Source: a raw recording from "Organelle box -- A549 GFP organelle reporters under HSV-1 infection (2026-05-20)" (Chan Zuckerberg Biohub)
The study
Live human lung adenocarcinoma A549 cells, each well carrying one GFP-tagged organelle marker, were left uninfected or infected with mCherry-tagged herpes simplex virus 1 (HSV-1) at MOI 3 and imaged by spinning-disk confocal every 3 h. The collection allows organelle reporters to be compared with and without infection.

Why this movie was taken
It is one of 16 fields from infected well C3, with COG8-GFP; 9 uninfected fields come from well D3. Nobody chose it for what it shows. Four panels of one field: top left, COG8-GFP (Golgi apparatus marker), a maximum projection that may not span the cells' whole depth; top right, label-free phase, one plane; bottom left, viral mCherry, which fills infected cells, one plane; bottom right, Hoechst (DNA), one plane. Eight frames at 0, 3, 6, 9, 12, 15, 18 and 21 h after virus addition; 0.349 µm per pixel. Fluorescence has fixed contrast and gamma 0.7; the brightest parts can saturate. No correction for bleaching, drift or focus. Cells can move, divide or detach unseen between frames; fields of one well may overlap and are not independent replicates.

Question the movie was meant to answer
Do the COG8-GFP signal, the cells' shape and the nuclei change over 21 h after virus addition, and if so, when, and how does this relate to each cell's mCherry signal?

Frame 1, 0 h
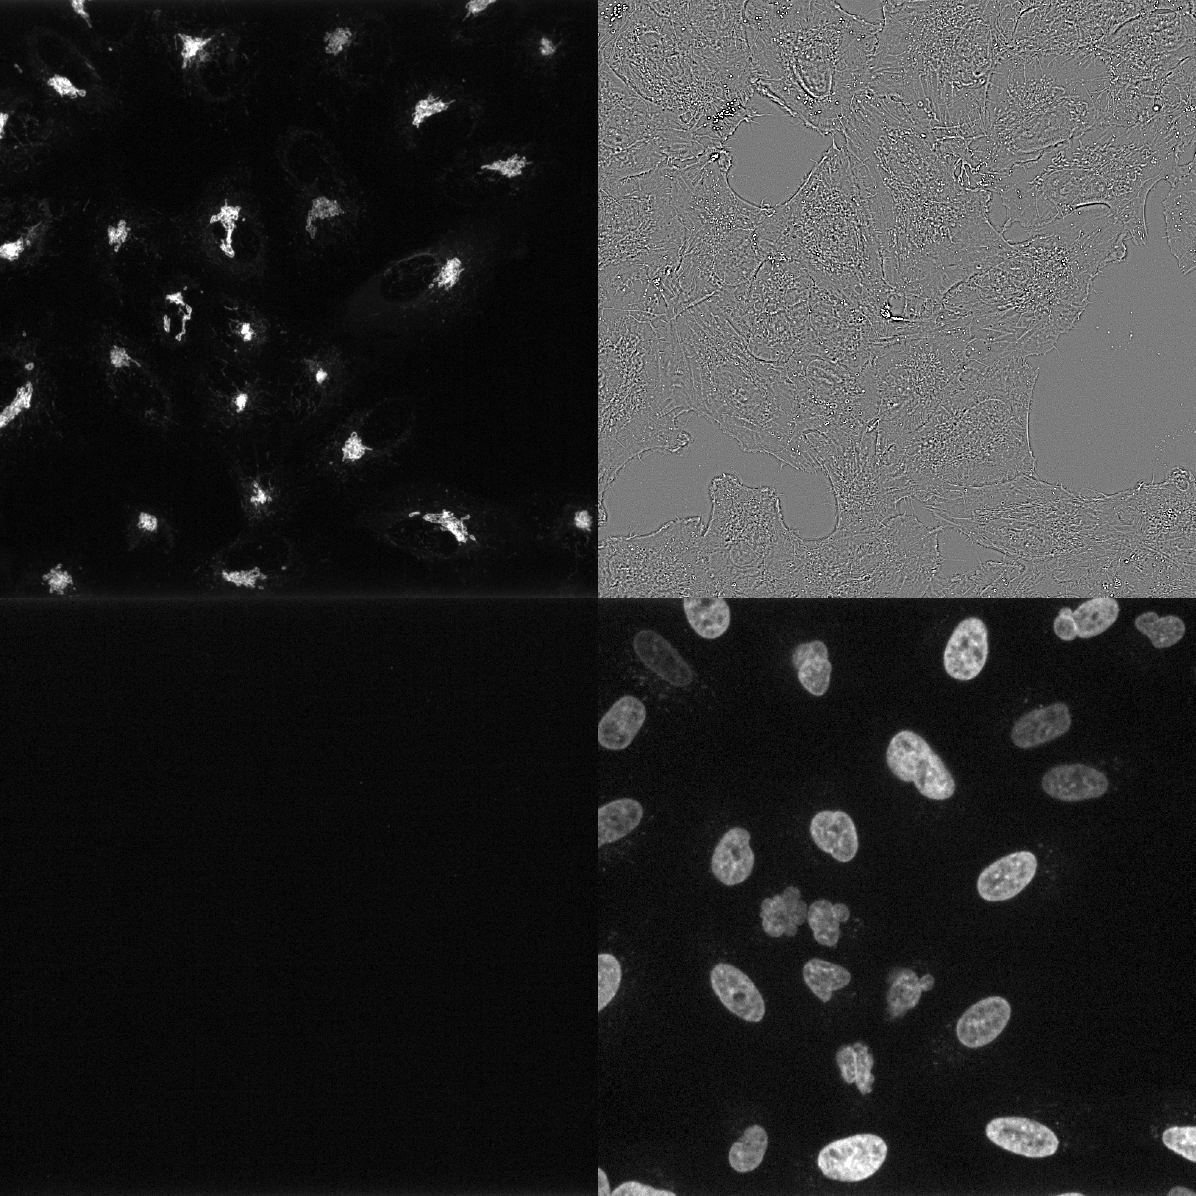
These A549 lung carcinoma cells carry COG8-GFP, a subunit of the conserved oligomeric Golgi complex. This complex tethers vesicles that return resident enzymes between cisternae, keeping glycosylation and Golgi organization in order. Microtubules normally gather the stacks into a ribbon beside the nucleus. HSV-1 replicates its DNA in the nucleus, then relies on Golgi-processed glycoproteins and on trans-Golgi or endosomal membranes for its final envelope; in other cell types, infection disperses the Golgi. The experiment asks whether that happens here, and whether it follows viral mCherry.

At 0 h the cells are in their starting state. Most hold COG8-GFP in one compact, convoluted juxtanuclear cluster; a few Golgi are stretched along or over the nucleus, so shape already varies before infection. The cells lie flat and spread, in a sheet with open gaps. No cell shows mCherry above background, as expected before viral genes are expressed, though this cannot tell which cells have taken up virus.

Most nuclei are smooth ovals with dark nucleoli in the Hoechst signal, but a central group is lobed or budded, several with small, tight Golgi. The virus has had no time to cause this; earlier faulty divisions are a plausible source. Later nuclear irregularity must be judged against this baseline.

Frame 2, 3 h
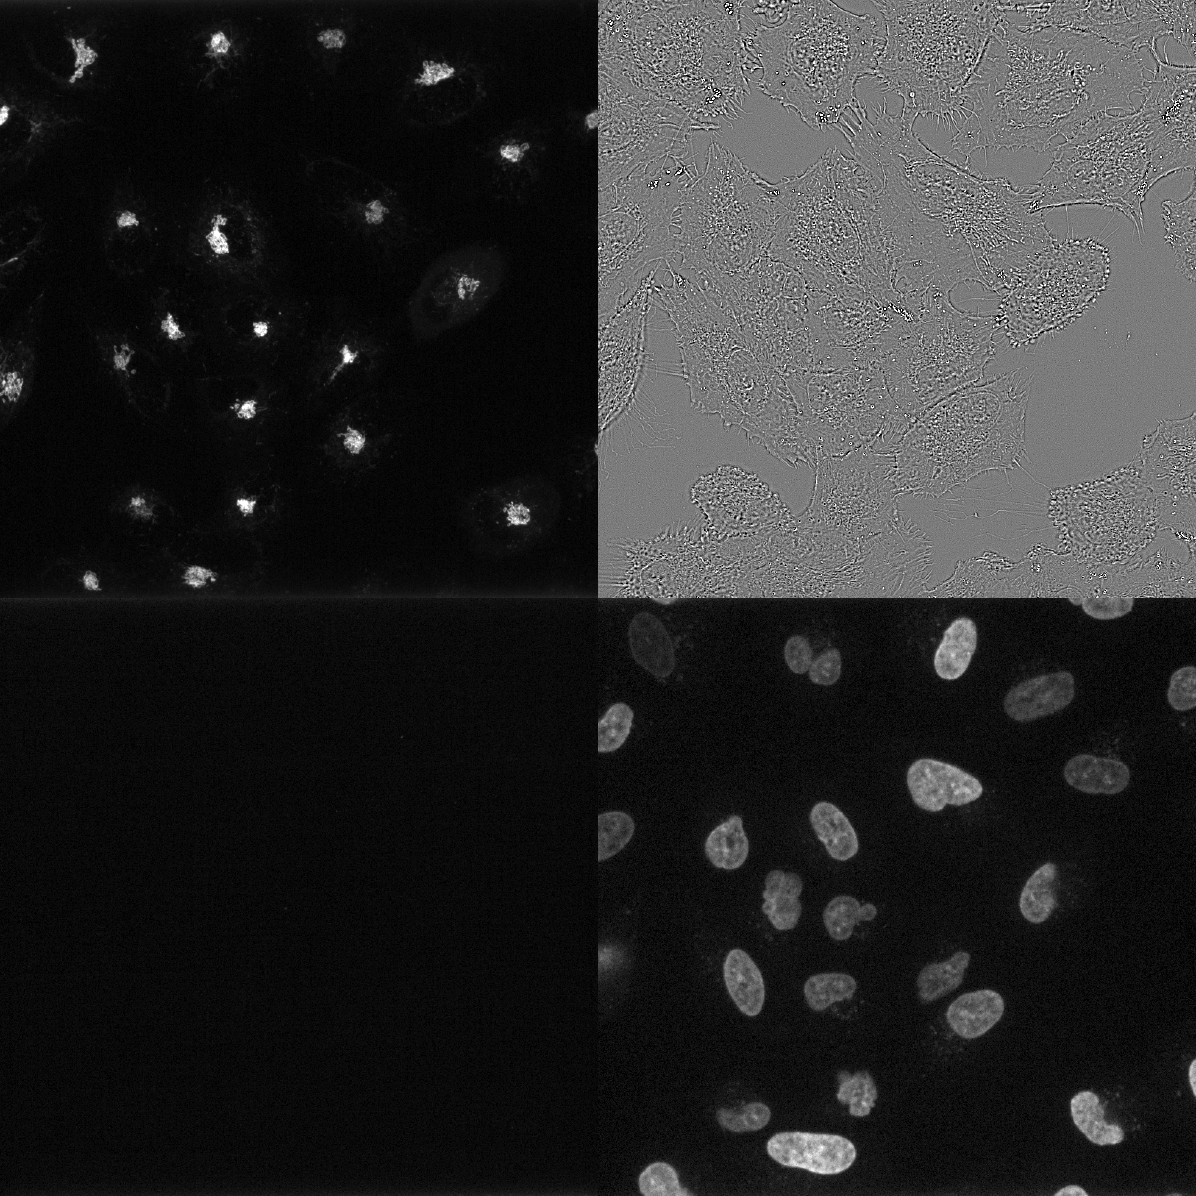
Several cells pull in and thicken over these 3 h, before any shows mCherry above background. Reporter silence does not exclude infection: HSV-1 can enter and start early transcription before enough reporter accumulates to see. Cells bordering the gaps have changed most, trading broad, flat margins for rounded, granular ones, probably through actomyosin contraction and weakened adhesion. The effect is still small, with bare substrate rising from about 12% to 15% of the field. Uninfected fields imaged the same way instead close their gaps over these 3 h, so imaging or ordinary motility is an unlikely cause; early infection and handling of this well both remain possible.

The Golgi is compacting, not dispersing. Several stretched ribbons, including a looped one in the central group, are now tight clusters. In two retracted cells on the right, previously oval nuclei are indented and COG8-GFP sits in the hollow, suggesting the nucleus bends around the crowded centrosome-Golgi region. Their faint cytoplasmic haze has increased, perhaps from greater thickness or more unbound COG8.

Some central lobed nuclei look smoother, which weakens my faulty-division explanation for them: part of that irregularity may be reversible deformation, although a single plane can hide lobes.

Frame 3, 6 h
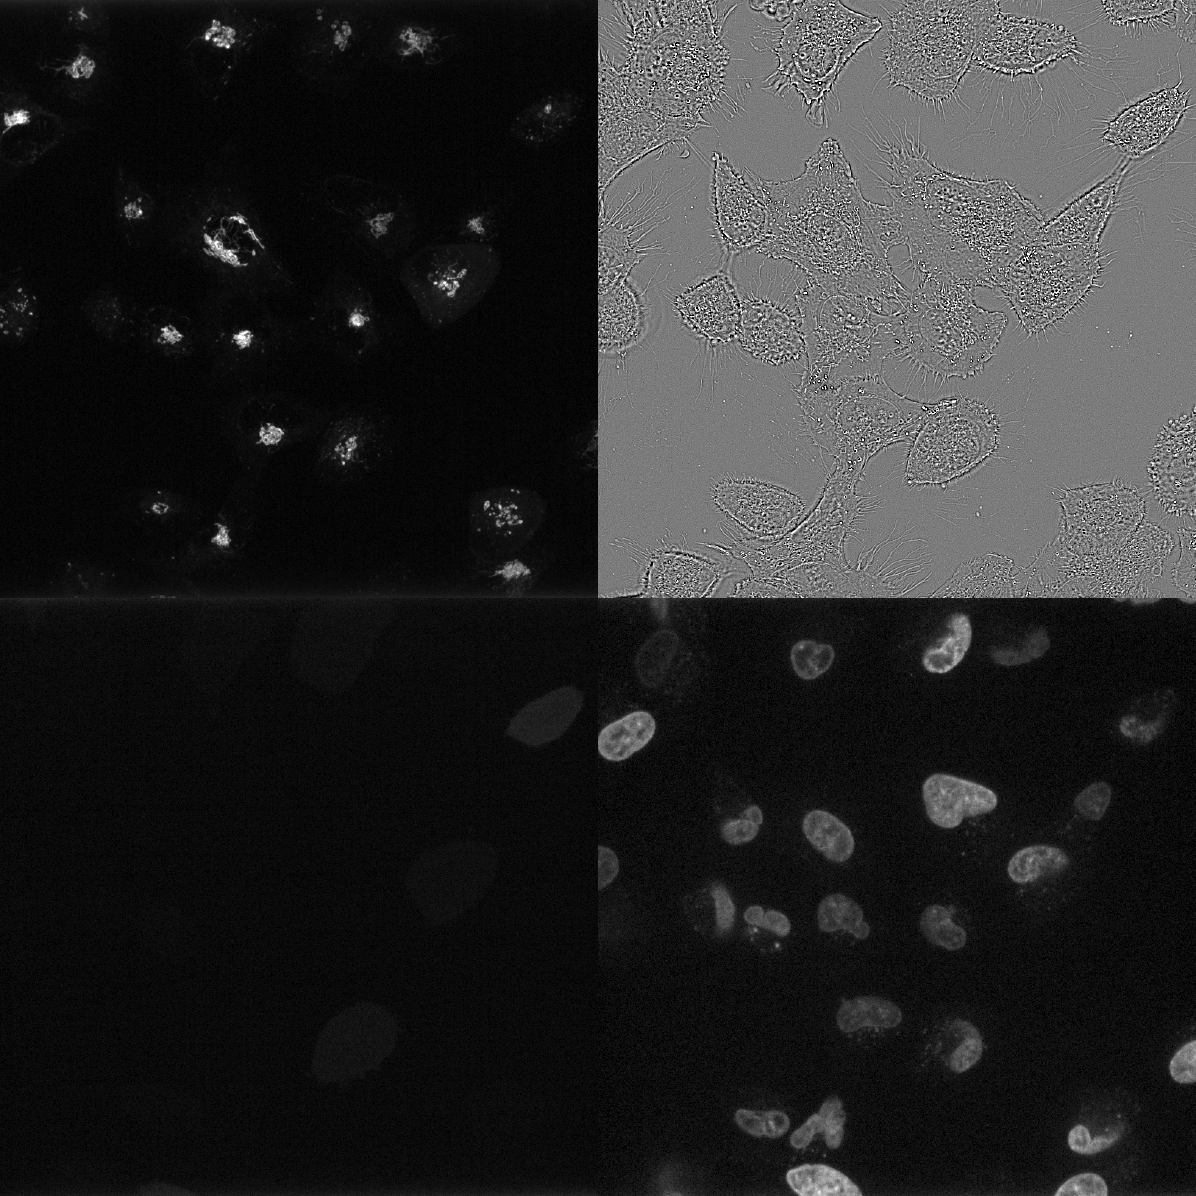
HSV-1 gene expression is now detectable: between 3 and 6 h, mCherry rises in four clear cells, brightest in a shrunken cell at upper right, with fainter traces in a few others. In that cell, COG8-GFP is mostly dim, scattered specks and the nucleus is a patchy crescent. In the lower-central positive cell, the Golgi has broken into puncta within the hollow of a bent nucleus.

The compaction seen at 3 h has therefore given way to fragmentation in several cells. In infected fibroblasts the Golgi likewise shrinks before it fragments, while microtubules detach from the centrosome (PMC7948757), so lost microtubule anchoring is a likely cause here; loss of COG8 from membranes could also dim the signal. Similar puncta occur at lower right and far left without clear mCherry, so the Golgi may change before the reporter is visible. One central cell instead spreads its Golgi around a smooth oval nucleus.

Retraction is far more widespread than mCherry. Bare substrate doubles to about 31% of the field and retraction fibres mark former attachments, while uninfected sheets have almost closed by now. This fits infection below detection, although a stress specific to this well is not excluded. More nuclei are indented; at the top, two weakly mCherry-positive cells show rim-rich chromatin, possibly early viral reorganization.

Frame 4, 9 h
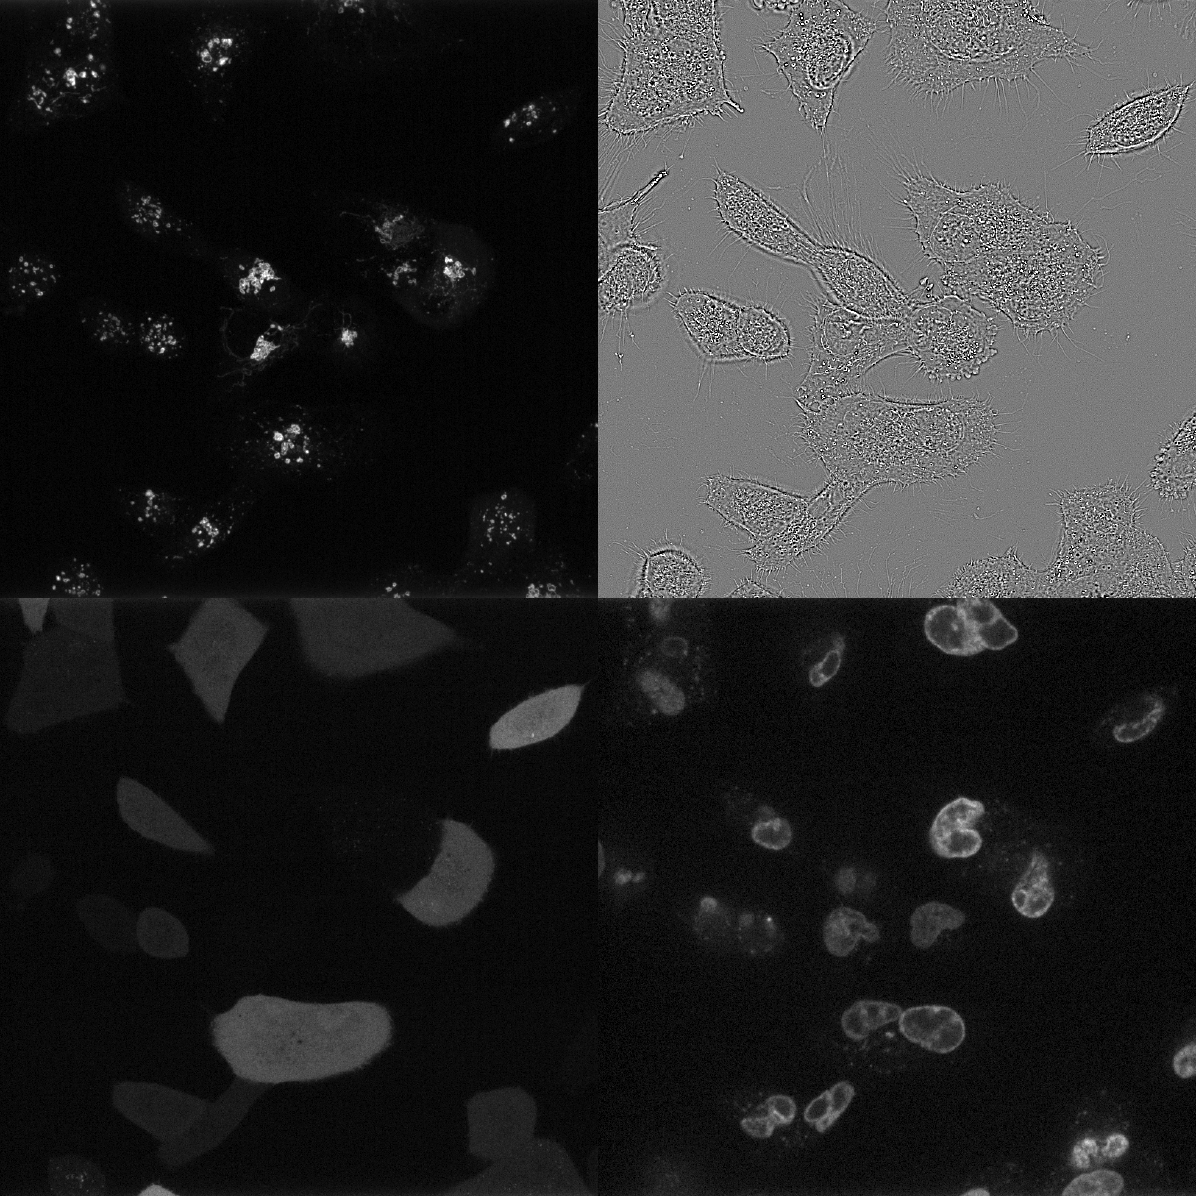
HSV-1 gene expression spreads through most of the field: about sixteen cells now carry mCherry, and the early ones have brightened. Chromatin in many nuclei is pushed into a rim around dark interiors, consistent with viral replication compartments displacing host DNA. One mCherry-negative cell at right shows it too, so nuclear change can precede visible reporter.

The lower-central positive cell has probably fused with its neighbour, which had no mCherry at 6 h. Their two outlines are now one, with mCherry level from end to end, touching nuclei and a shared Golgi cluster. A top pair, again one positive and one negative cell at 6 h, looks the same. Viral glycoproteins gB, gD and gH/gL can drive such fusion. At right, by contrast, mCherry stops sharply at a boundary, so that pair remains separate.

Golgi fragmentation largely tracks mCherry: many positive cells hold scattered puncta, while central negative cells keep compact clusters despite retraction, which now bares about 40% of the field. The match is imperfect, since the right-hand crescent-shaped positive cell stays clustered. The upper-right cell's puncta have brightened, weakening my suggestion of lasting COG8 loss there.

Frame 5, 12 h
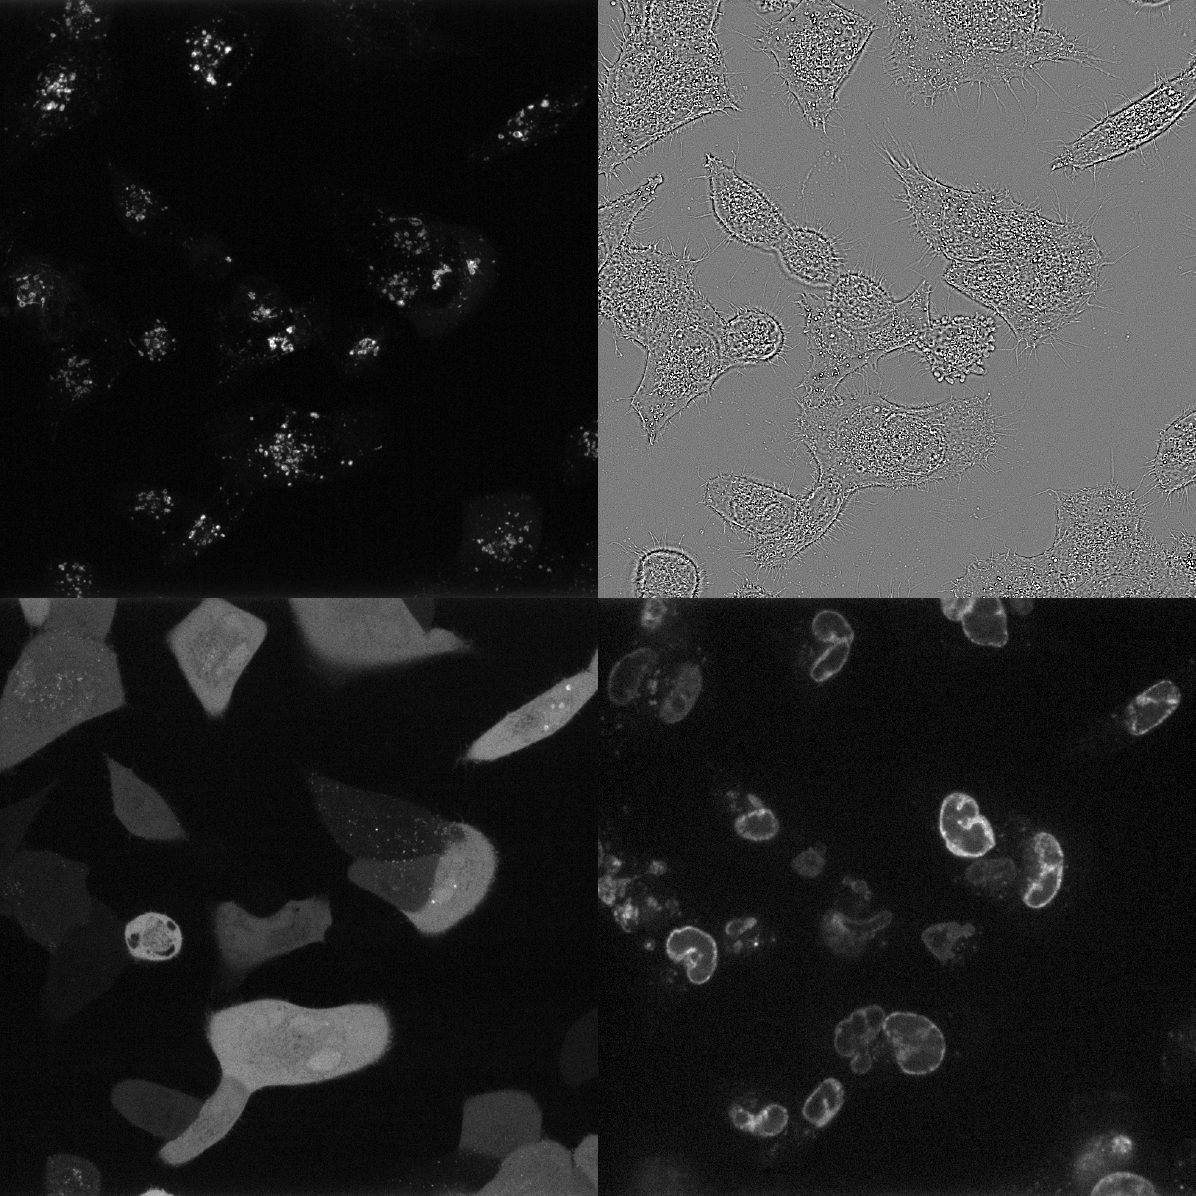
HSV-1 gene expression is now strong across most of the field: early mCherry cells have brightened, and the central cell and both neighbours of the right-hand crescent cell have turned positive. Sharp steps in mCherry between those three cells show that their cytoplasms have not mixed, whereas the lower-central cell stays even around two nuclei, supporting fusion there.

Golgi breakdown advances with expression. The crescent cell's upper neighbour trades a tubulated cluster for scattered puncta, and the lower-central Golgi spreads into finer pieces. The crescent cell remains the exception, bright yet clustered. Rim-bound chromatin is clearer in several nuclei. In the lower-central cell an mCherry-rich oval lies within the nuclear region, possibly reporter entering a replication compartment.

Retraction is not one-way: two weakly positive cells at left have respread. The one at the edge flattens with its DNA split into many separate clumps; a failed division or nuclear fragmentation could do this. Their neighbour has instead rounded up, with bright mCherry around dark vacuoles and patchy DNA, suggesting severe injury; thickening may add to its brightness. Above the centre, a reporter-negative cell that was one elongated body at 9 h is now two rounded bodies with unequal DNA, possibly an aberrant division or a deep constriction. A blebbing central cell still lacks mCherry.

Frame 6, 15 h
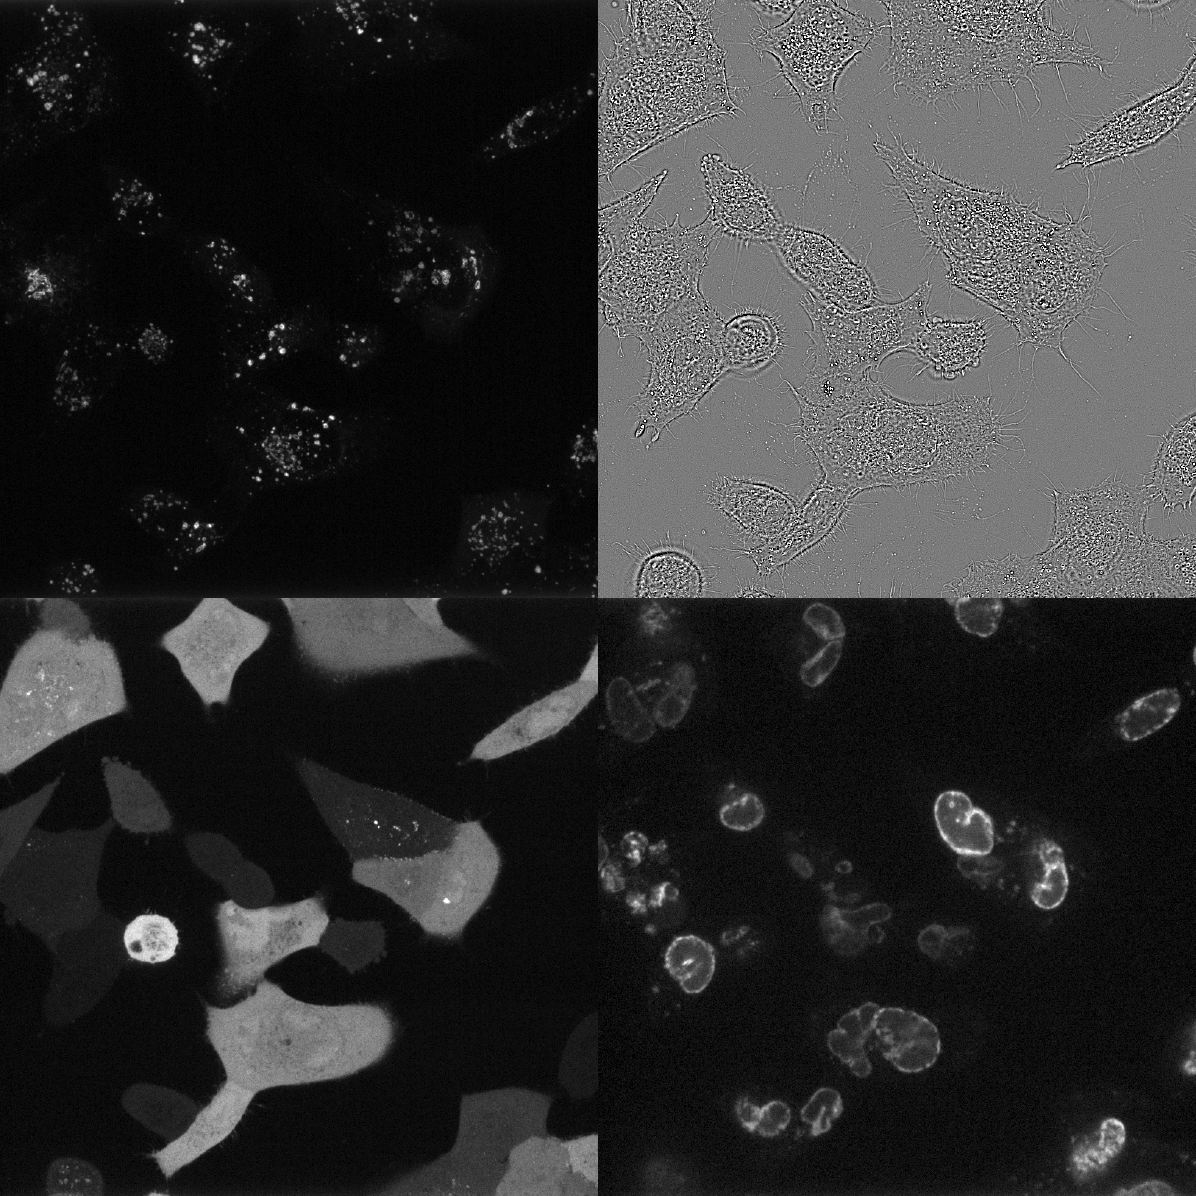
HSV-1 expression reaches the remaining central cells while their Golgi breaks down. The central polygonal cell brightens sharply, its mCherry now slightly higher over the nucleus than in the cytoplasm, and its chunky COG8-GFP clusters give way to separate puncta. The blebbing cell beside it is now weakly mCherry-positive, and its compact Golgi has scattered. Even the crescent cell is no longer an exception: its large cluster has shrunk to a small remnant and an arc of puncta. Against the trend, the weakly positive left-edge cell with clumped DNA gathers its Golgi, scattered at 6 to 9 h, into a tight cluster, so dispersal can reverse at low expression.

Matching mCherry does not prove fusion here. The two rounded bodies above the centre share one elongated outline with even, weak mCherry, but they came from a single cell at 9 h, so rejoining or an incomplete division explains them better than fusion of strangers. The crescent cell's lower neighbour has risen threefold yet stays about 30% dimmer across a softer step, and its own expression could account for that. The lower-left neighbour of the fused cell has risen to match or slightly exceed it across their neck, with the same ambiguity.

The rounded left cell stays intact and brightens as its vacuoles dwindle. The lower-central mCherry-rich oval has faded, weakening my suggestion of a stable replication compartment.

